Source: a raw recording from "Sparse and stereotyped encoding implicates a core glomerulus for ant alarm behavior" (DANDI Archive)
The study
The authors image the antennal lobe, the brain's first smell centre, in living clonal raider ants (Ooceraea biroi) to ask how alarm pheromones are represented across its glomeruli and how alike this is between individuals. Odours are alarm pheromones, general odorants or paraffin oil (negative control).

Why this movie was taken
It is one of many recordings in the unilateral alarm pheromone set, not chosen for what it shows. A worker 97-104 days into adulthood (ObirOrco-QF2, 15xQUAS-GCaMP6s) received 48% 4-methyl-3-heptanone from 2.3 to 7.3 s. GCaMP6s in olfactory sensory neuron axons brightens as calcium rises. Two-photon imaging of the right lobe; up is lateral, right anterior, but the picture may be rotated or mirrored. 40 volumes, about 1.2 s apart, 0 to 47.18 s; 0.385 µm per pixel. Left: fluorescence, dim planes brightened. Right: largest rise over the first two volumes, black 0% or less to white +192%; falls are not shown. Only 8 of 33 planes (35-140 µm deep, 15 µm apart) are projected, so depths overlap. Sideways movement was corrected; bleaching was not. Tissue movement or depth drift can cause speckle, patches or bright edges at right.

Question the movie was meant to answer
Does calcium in the sensory axons change around the odour, and if so where, when and for how long?

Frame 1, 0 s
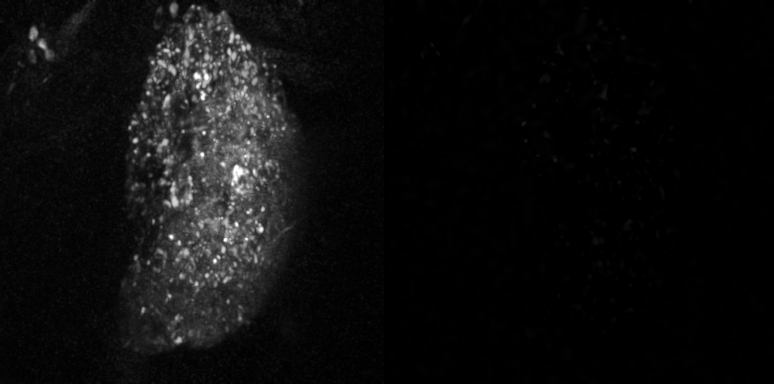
The antennal lobe is at rest, about two seconds before the alarm pheromone arrives. Olfactory sensory neurons in the antenna send their axons here and end in glomeruli, small balls of synapses where they contact projection neurons and local interneurons. In insects generally, neurons carrying the same odorant receptor converge on the same glomerulus, so an odour's identity becomes a pattern of active glomeruli; this ant has about 500. Receptors paired with the co-receptor Orco depolarise the neuron, spikes run down the axon, and calcium enters the terminals to trigger transmitter release. GCaMP6s, driven from ObirOrco, reports that calcium in the sensory axons, not in their partners.

The experiment asks which terminals respond to 4-methyl-3-heptanone, an alarm pheromone that alerts nestmates, and for how long.

For now, the axons fill an elongated lobe with a fine mesh and many bright puncta and small clumps. This brightness combines reporter amount with resting calcium, so bright spots need not be active; some may be axon swellings or reporter aggregates. The rise map holds only faint, scattered specks with no glomerulus-sized patch, but this volume is part of its own baseline, so near-zero change is partly built in and cannot rule out steady spontaneous firing.

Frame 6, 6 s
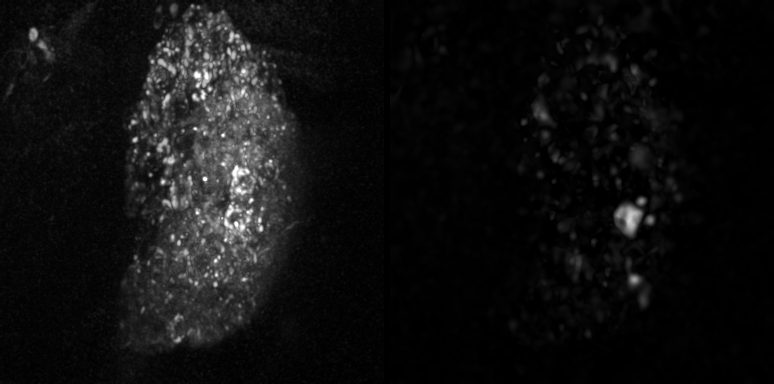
A few glomeruli are now responding to the alarm pheromone while most of the lobe stays near baseline. Small spots of raised axonal calcium appear by about 4 s, one in the anterior middle of the lobe and a pair further medially, and strengthen by 5 s. Beside the first spot, a larger, glomerulus-sized patch emerges as a faint ring at 5 s and becomes the strongest response by 6 s, with matching new brightness in the raw fluorescence.

Probably, neurons whose receptors bind 4-methyl-3-heptanone are firing and calcium is entering their terminals. The ring may mean these terminals lie mostly in the glomerulus's outer shell. The larger patch's lag could reflect lower receptor sensitivity, odour build-up or GCaMP6s's slow rise.

The lobe-wide speckle at 2 s and a medial haze at 4 s both fade, so they are more likely tissue movement. A patch at the posterior-lateral edge also rises at 5 s, to about 59% at its peak, when it is stronger than the large patch (34%). The axon texture around it then matches baseline closely, so movement explains it poorly and it is probably another responder; at 6 s it persists, but speckle returns around it.

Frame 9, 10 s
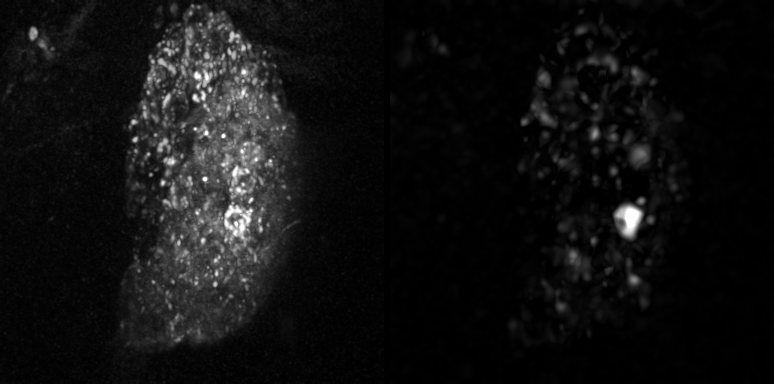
The strongest glomerulus keeps gaining axonal calcium past the end of the odour at 7.3 s. It rises at 7 s and stays strong at 8 and 10 s, its core near the top of the scale, so further increase could be hidden. Its terminals also brighten as a ring in the raw fluorescence, and the map keeps one dim notch, consistent with uneven terminal density.

The neighbouring small spots and the medial pair instead weaken, so the responders differ in time course. Probably the large glomerulus's neurons still fire, driven by lingering pheromone or slow receptor shut-off, with GCaMP6s's slow decay prolonging the signal; the smaller spots may be adapting or have less sensitive receptors.

A smooth, rounded patch lateral to the main one becomes clearer by 10 s, possibly a weaker, slower glomerulus. Scattered speckle also grows from 8 s, especially laterally, so depth drift could contribute to this and to the posterior patches.

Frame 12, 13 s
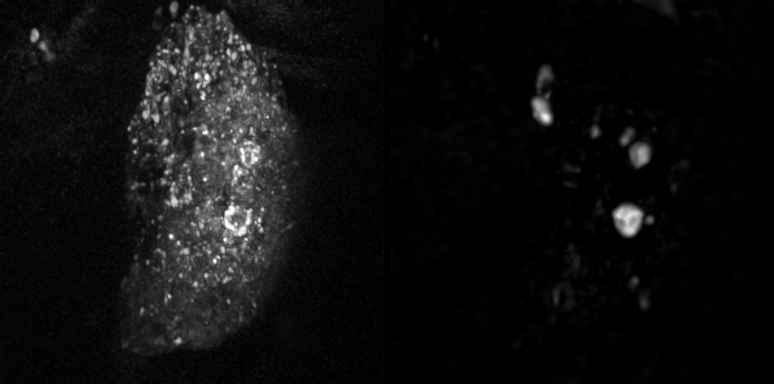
At least two glomeruli are still responding about six seconds after the pheromone ended. The rounded patch lateral to the main one gains axonal calcium from 10 to 12 s, and by 13 s its terminals also form a ring in the raw fluorescence, so it is very likely a second, slower glomerulus. Lingering odour or slow receptor shut-off could sustain its input.

At 13 s the lobe-wide speckle vanishes within one volume, probably because the tissue returned close to its baseline depth. Most of the earlier scattered speckle was therefore probably displacement. The strongest glomerulus now looks dimmer and shows three subdivisions instead of one notch, so that notch partly reflected depth, and its calcium decline is uncertain.

A strong patch at the posterior-lateral edge, peaking near 170%, with a fainter ring beside it, stands out as the speckle clears. It lies where a patch first rose at 5 s, the last time the tissue sat close to baseline. Its terminals have therefore probably been active since the odour, with the displacement between weakening them in view. It is a probable third responder, though local movement could still affect its brightness.

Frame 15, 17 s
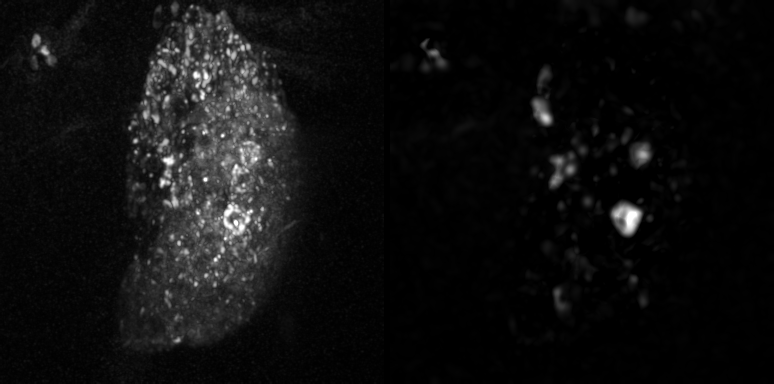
The strongest glomerulus still holds high axonal calcium nearly ten seconds after the pheromone ended. Its lateral neighbour drops as the tissue moves from 13 to 15 s, then holds level to 17 s, so its neurons also still receive drive; that step is too sudden and too close to a depth change to read as calcium clearance. The main glomerulus's single notch returns along with the speckle, and one side is near the top of the scale again, so its dimming at 13 s was probably a depth effect rather than calcium decline.

An irregular cluster in the posterior middle of the lobe appears at 15 s, about seven seconds after the odour ended, strengthens by 16 s and persists. In the raw fluorescence its clumps brighten by about half from 13 to 16 s, while the axon texture around them changes little. A late rise in axonal calcium is therefore likelier than a depth shift, though the frames do not show whether the odour or spontaneous firing caused it. The posterior-lateral patch persists but fluctuates between volumes, faster than GCaMP6s decay would readily explain, so movement contributes. Structures outside the lobe also change shape at 17 s, consistent with displacement.

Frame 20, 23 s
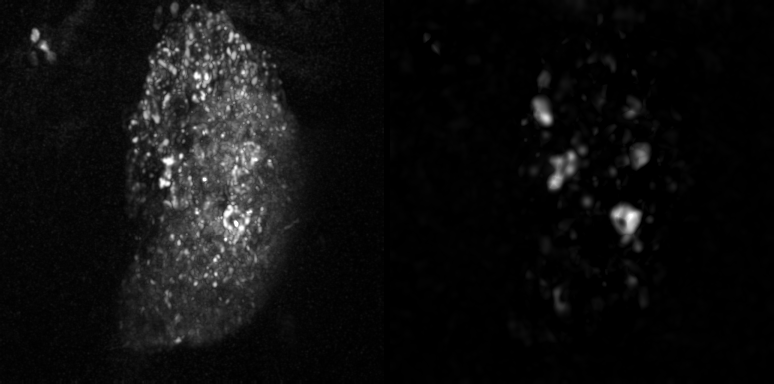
The strongest glomerulus still holds raised axonal calcium about 16 s after the pheromone ended, but is probably starting to decline. Part of it stays near the top of the scale to 21 s, while its average rise falls slowly from about 94% at 17 s to 73% at 23 s and the notch darkens. A small patch appears on its medial side by 22 s, so a depth shift could contribute. GCaMP6s usually decays within a few seconds, so these neurons probably kept firing long after 7.3 s, through lingering pheromone or slow receptor shut-off. In fruit flies too, sensory axons can stay active after an odour ends, with odour-dependent time courses (PMC5960692). The lateral neighbour stays weaker, with no clear further trend.

The posterior middle cluster strengthens to about 19 s, then holds. Its shape matches the axon clumps in the raw fluorescence, which were already present but dimmer before the odour response spread. The terminals there have therefore probably gained calcium in place, late and without a clear link to the odour. The posterior-lateral patch persists, but the partial ring beside it shrinks abruptly to a compact spot at 19 s, which suggests movement rather than calcium clearance.

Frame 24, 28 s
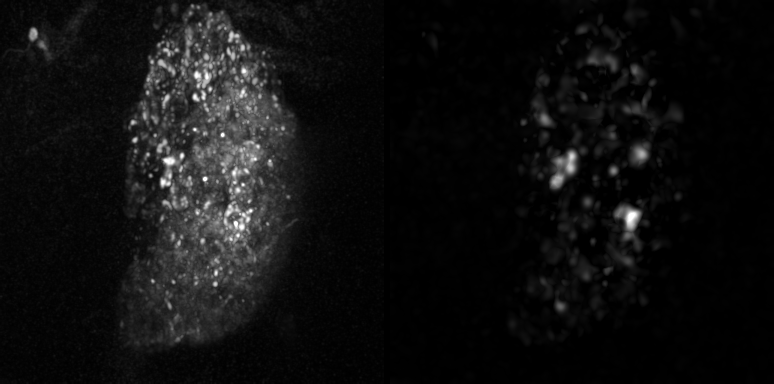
The strongest glomerulus still carries raised axonal calcium about 20 s after the pheromone ended, but over a smaller area. Its anterior side stays near the top of the scale throughout, while its posterior and medial parts weaken, most clearly at 28 s, when its ring in the raw fluorescence also becomes less distinct. Speckle spreads from the medial lobe at 25 s to most of the lobe by 28 s, and a structure outside the lobe changes shape, so the tissue has shifted again. However, the lobe now looks much as it did at 10 to 12 s, when the patch was full-sized and saturated. Its average rise is now about 60% against 106% then, so calcium is probably clearing from many of its terminals.

The lateral neighbour changes from a ring to a compact core without fading overall, so its neurons probably still receive some drive too.

The posterior-lateral patch fades unevenly to a remnant by 28 s. It was equally weak at 10 to 12 s in this tissue position, so displacement explains its loss and its calcium cannot be judged. The posterior middle cluster instead brightens at 28 s and is far brighter than at 10 to 12 s, which displacement does not explain, so its terminals probably hold raised calcium.

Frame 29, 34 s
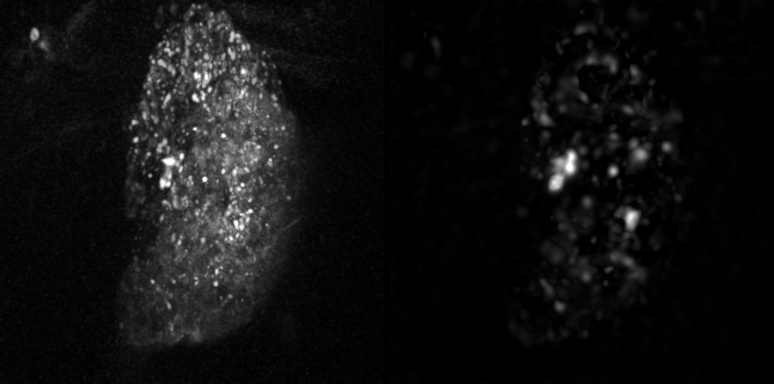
The strongest glomerulus is losing axonal calcium slowly, but its terminals remain above baseline about 27 s after the pheromone ended. Its patch dims and narrows in small steps from 29 to 34 s, leaving a compact anterior core no longer at the top of the scale. Lobe-wide speckle stays roughly steady meanwhile, and much as it was at 10 to 12 s, when the whole patch was bright, so a depth shift explains this loss poorly; uncorrected bleaching is too slight to account for it. Probably fewer of its neurons are still firing as lingering odour or receptor activation wanes.

The lateral neighbour also weakens slightly after 29 s, suggesting its drive is fading too. A small spot beside it brightens between 31 and 33 s and persists while its surroundings stay the same. It is probably a local calcium rise in a few axons, too late and too small to assign to the odour.

The posterior middle cluster keeps brightening, especially from 30 s, and peaks at about 33 to 34 s while the texture around it barely changes. Its clumps are roughly twice as bright in the raw fluorescence as at 12 s. Late firing, or another lasting rise in axonal calcium, is therefore likelier than displacement; its trigger is unknown.

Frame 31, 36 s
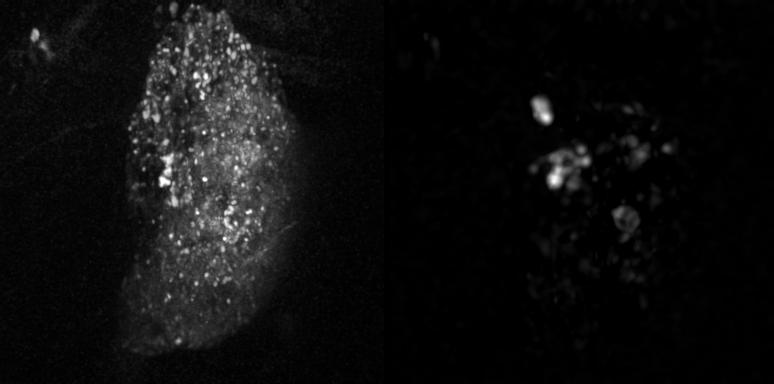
The strongest glomerulus still holds raised axonal calcium about 29 s after the pheromone ended, but much less than before. Little changes from 34 to 35 s; then at 36 s most of the speckle vanishes within one volume, as at 13 s, probably because the tissue returned near its baseline depth. The glomerulus again appears whole, as a dim, subdivided ring. Its average rise is about 22%, against about 92% at 13 s in a similar position, so most of the calcium has cleared. Position changes its apparent outline, but not enough to explain this.

The lateral neighbour has also fallen, from about 70% at 13 s to 27%, and remains weakly raised. The small spot beside it, present since 33 s, persists at nearly full strength through the change of position, which supports a real local rise.

The posterior-lateral patch returns as strong as at 13 s, with brighter clumps in the raw fluorescence. Its reappearance in both low-speckle volumes favours a sustained response hidden by displacement in between, though shared local distortion is possible.

The posterior middle cluster spreads into a ring of clumps and stays strong, at about 63%, where almost nothing showed at 13 s in this position. That makes displacement an unlikely cause and supports a late calcium rise.

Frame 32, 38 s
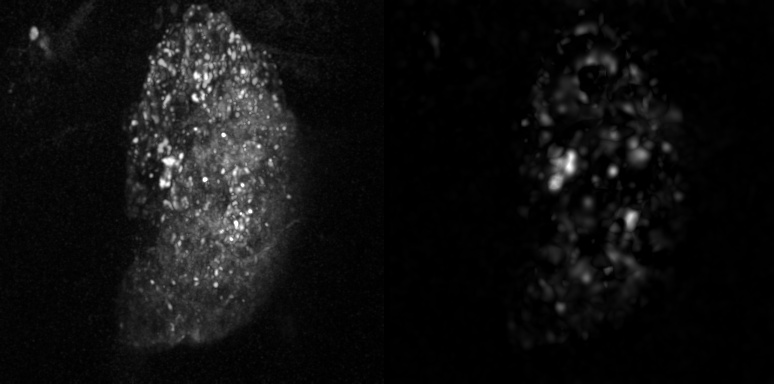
The strongest glomerulus still shows raised axonal calcium about 31 s after the pheromone ended, but this interval says more about tissue position than firing. Lobe-wide speckle returns by 38 s, and a structure outside the lobe changes shape in the raw fluorescence, so the lobe has probably shifted in depth again. The glomerulus's dim ring becomes a brighter, compact anterior core, much as before 36 s. Renewed firing is therefore unlikely to explain the brightening.

The lateral neighbour remains raised as a rounded core. The small spot beside it keeps its brightness across the shift, so it does not simply depend on position and is probably a real, local rise.

The posterior-lateral patch drops to a remnant within one volume, faster than GCaMP6s would readily clear from such a high level. Its terminals may still be active but displaced from view; their calcium cannot be followed here.

The posterior middle cluster loses its ring and becomes bright clumps, so its shape depends on depth, but its overall rise is similar in both positions. Its terminals therefore probably still hold raised calcium, whatever set it off.

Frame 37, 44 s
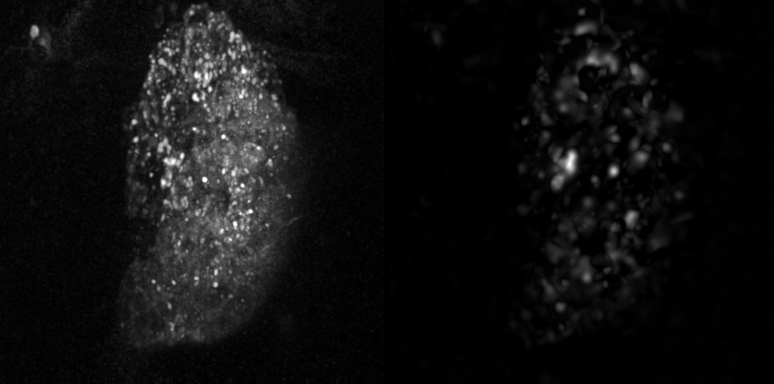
The two responding glomeruli are probably clearing axonal calcium slowly, though both remain above baseline about 37 s after the pheromone ended. The strongest one's compact core dims in small steps from 38 to 44 s, its average rise falling from about 34% to 20%, and the lateral neighbour's rounded core fades unevenly over the same period. Speckle keeps much the same pattern, so the tissue seems to hold a nearly constant, displaced depth. A punctum between the lateral neighbour and the posterior middle cluster, whose brightness has followed tissue position, stays as bright as before, so bleaching or a lobe-wide shift would not easily explain the loss; slow local drift still could. A decline over many seconds is slower than GCaMP6s decay alone, so residual firing is probably tapering as lingering pheromone or receptor activation wanes.

The posterior middle cluster declines more slowly, by about a fifth: its largest clump stays bright while the adjoining medial clump weakens slightly. Its late calcium rise is probably beginning to clear too. The posterior-lateral patch does not return, so its terminals' calcium remains unknown.

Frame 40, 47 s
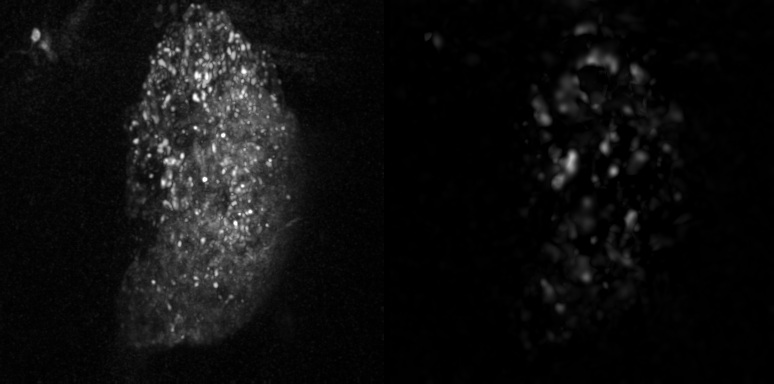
The strongest glomerulus still holds weakly raised axonal calcium about 40 s after the pheromone ended, as its compact core dims slightly further by 46 to 47 s. This fits continued slow clearance, with its neurons probably firing less. Its lateral neighbour nearly disappears at 46 s and partly returns at 47 s; that dip is more likely displacement than abrupt silencing and renewed firing.

A patch reappears near the posterior-lateral edge at 47 s, as some surrounding speckle thins. If these are the same terminals, their return as the tissue moves partly back toward baseline supports sustained activity, though shared distortion remains possible. A compact medial spot, matched by a bright punctum, appears at 45 s and fades by 47 s, probably an axon swelling moving through depth, though brief firing is possible.

The posterior middle cluster now dims further but is still well above its level before 13 s. Its late rise has therefore lasted more than 30 s and is only partly cleared. The movie supports prolonged responses in at least two glomeruli, but recording ends before clear recovery to baseline.

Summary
Olfactory sensory neurons carry odour signals from the antenna to glomeruli in the antennal lobe, and GCaMP6s reports calcium in their axons. During the alarm pheromone (2.3 to 7.3 s), axonal calcium rose in a few places: small spots by about 4 s, a posterior-lateral patch by 5 s, then one strong anterior-middle glomerulus by 6 s. That glomerulus kept brightening after the odour ended, while the small spots weakened. A lateral neighbour rose more slowly, forming a clear ring by 13 s. Both main responders declined slowly but stayed weakly raised at 47 s, so their neurons probably kept firing, through lingering pheromone or slow receptor shut-off.

The lobe repeatedly shifted, probably in depth, and came back near its starting position at 13 and 36 s. Much of the scattered signal between is therefore displacement. The posterior-lateral patch was strong in both of these volumes. A posterior middle cluster brightened from about 15 s, peaked near 33 s and was still raised at the end; comparing volumes in similar positions shows that displacement does not explain it.

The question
The movie answers largely yes: axonal calcium rises after odour onset, in a few glomeruli rather than across the lobe. The strongest begins at about 5 s, is clear at 6 s and stays very bright to about 21 s. Its average rise falls from about 92% at 13 s to 22% at 36 s in similar tissue positions. Its lateral neighbour becomes clear from 10 to 13 s and falls from about 70% to 27% between the same volumes. The posterior-lateral patch is a probable third responder, with onset at about 5 s. In two other trials of this ant, at 48% and 3% of the same pheromone, rises recur at all three sites. Sparse responses fit earlier work, in which two-month-old workers showed a median of two responding glomeruli to this compound (PMC11265976). Full duration is unknown, because recovery is not complete by 47 s. Depth shifts and uncorrected bleaching blur decay times, only 8 planes are shown, and without a paraffin oil trial odour specificity is untested.

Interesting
1. Terminals may differ in persistence. Between 13 and 36 s, the strongest glomerulus loses about three quarters of its rise while the posterior-lateral patch stays as strong (about 90%). The two other trials show the same contrast. Receptor shut-off or presynaptic inhibition could differ. Confidence is moderate, since the patch is clear only in some tissue positions. Test: repeat trials with depth correction, measured odour clearance and a GABA receptor blocker.

2. The two main responders appear as rings with internal divisions, at 13 s and again at 36 s for the strongest. Sensory terminals may occupy mainly the outer shell, leaving the core to other neurons. I am fairly sure of the shape, less of the cause. Test: high-resolution imaging of labelled axons with a synaptic stain.

3. The posterior middle cluster starts about seven seconds after the odour ends. Its raw clumps become roughly two to three times brighter while the axons around them look unchanged, so a real, late calcium rise is likely. No comparable rise appears there in the two other trials of this ant, which favours spontaneous activity over a response to the odour, although late bright spots elsewhere in those trials show that such events occur. Confidence in the rise is fairly high, in its cause low. Test: long recordings without odour, paraffin oil trials and a calcium-insensitive reference label.

